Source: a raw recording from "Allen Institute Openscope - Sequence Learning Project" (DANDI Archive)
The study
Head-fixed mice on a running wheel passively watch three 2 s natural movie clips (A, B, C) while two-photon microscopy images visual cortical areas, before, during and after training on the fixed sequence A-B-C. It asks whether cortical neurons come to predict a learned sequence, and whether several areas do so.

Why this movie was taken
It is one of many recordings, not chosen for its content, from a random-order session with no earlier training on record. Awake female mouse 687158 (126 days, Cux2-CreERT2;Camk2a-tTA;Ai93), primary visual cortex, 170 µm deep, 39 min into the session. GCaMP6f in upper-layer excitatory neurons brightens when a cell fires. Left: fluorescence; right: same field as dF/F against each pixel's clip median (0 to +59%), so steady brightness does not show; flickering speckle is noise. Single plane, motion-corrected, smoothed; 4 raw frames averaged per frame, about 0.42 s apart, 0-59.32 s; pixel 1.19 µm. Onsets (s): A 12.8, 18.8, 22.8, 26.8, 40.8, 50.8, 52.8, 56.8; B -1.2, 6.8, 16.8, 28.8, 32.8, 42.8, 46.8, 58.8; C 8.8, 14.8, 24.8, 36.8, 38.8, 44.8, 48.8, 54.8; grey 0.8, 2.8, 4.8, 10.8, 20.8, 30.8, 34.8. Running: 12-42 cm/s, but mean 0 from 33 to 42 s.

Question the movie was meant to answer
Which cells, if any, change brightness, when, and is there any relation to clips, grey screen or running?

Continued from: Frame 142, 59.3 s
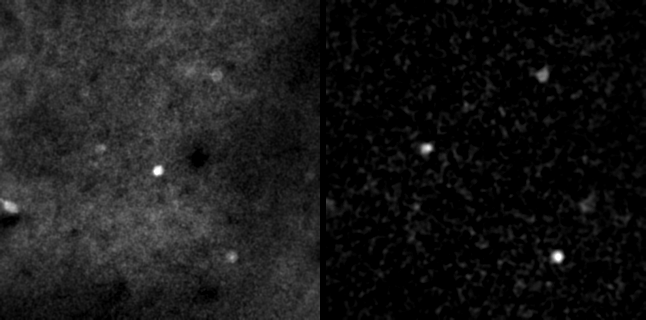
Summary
Upper-layer excitatory neurons in primary visual cortex combine visual input with local activity and arousal. Their spikes admit calcium, which brightens GCaMP6f. Over this minute most cells fired in sparse bouts of about 0.4 to 2 s, and small, changing groups took turns. Part of this was locked to the clips. A ring-shaped cell fired in every B, peaking 1.0–1.3 s in (8.0, 29.9, 43.8, 48.0 s), and particular cells returned at 1.2–1.7 s of C (10.1–10.5, 16.0, 26.1–26.5, 56.0 s). After grey, A recruited about ten scattered somata at 13.0 s and eleven at 23.1 s, against a typical one per frame; different cells took over within a second. The neuropil signal fell 3–7% whenever a clip gave way to grey and rose 3–8% when a clip returned. Grey did not silence the tissue: one lower soma fired at 11.4, 21.5 and 31.6 s. Neurons still burst while the mouse was stationary (34.1–38.3 s). Many cells rose at 42.1 s, late in A as running resumed.

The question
Answered in part. Many scattered cells changed brightness, during clips and grey alike. The ring cell is a clear B cell: it fired in all eight Bs (the last cut off at 0.5 s) and in no A, C or grey. A neuron beyond it fired at about 1.6 s in five of seven Bs, one upper soma at 1.2–1.3 s in five of eight Cs, and a cell high toward the side at 1.5–1.7 s in six of eight Cs. A few cells preferred A but missed about half its presentations. Both broad somatic surges came 0.2–0.3 s into A after grey. B after grey while running gave almost none (7.2 s), and neither did B and C after grey around the stop (33.2, 37.0 s), so grey alone is not sufficient; only two such A onsets were seen. The tissue stayed steady, so movement is an unlikely cause. Running is not required for firing (38.3 s). While the mouse was still, the ring cell's B response was less than a third of its size when running (34.1 s) and the C cells were silent in two Cs. Locomotion gain, known from other work (PMC5030095), would fit, but one stop cannot prove it. Learning cannot be judged.

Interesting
1. Grey may evoke offset firing. The same lower soma fired 0.2–1.2 s into three of five greys that followed a clip (11.4, 21.5, 31.6 s), and a ring-shaped soma above the compact body was raised in four (2.1, 11.4, 21.5, 31.6 s). Neither fired in the grey at 34.8 s, when the mouse was still. This could signal clip offset or release from inhibition. Identity is secure; confidence in the cause is moderate, because the responses were not obligatory. Aligning the session's traces to every grey onset, split by preceding clip and running, would test it.

2. Single cells mark moments of a clip with variable strength: the ring cell's followed peaks differ about sixfold, yet their timing stays within about 0.3 s. In other work, responses to repeated movies are likewise sparse episodes with precise timing and unstable gain (PMC8397750). I am confident of the timing, not of what sets the gain. Regressing peak size on running speed and pupil size across the session would test arousal.

3. The compact central body stays bright with dF/F near zero in almost every frame (0.0–59.3 s). It may be an overexpressing, unhealthy neuron with GCaMP in its nucleus, or an autofluorescent cell. I am confident it is steady, not why. Red-channel imaging, a z-stack and histology would separate these.

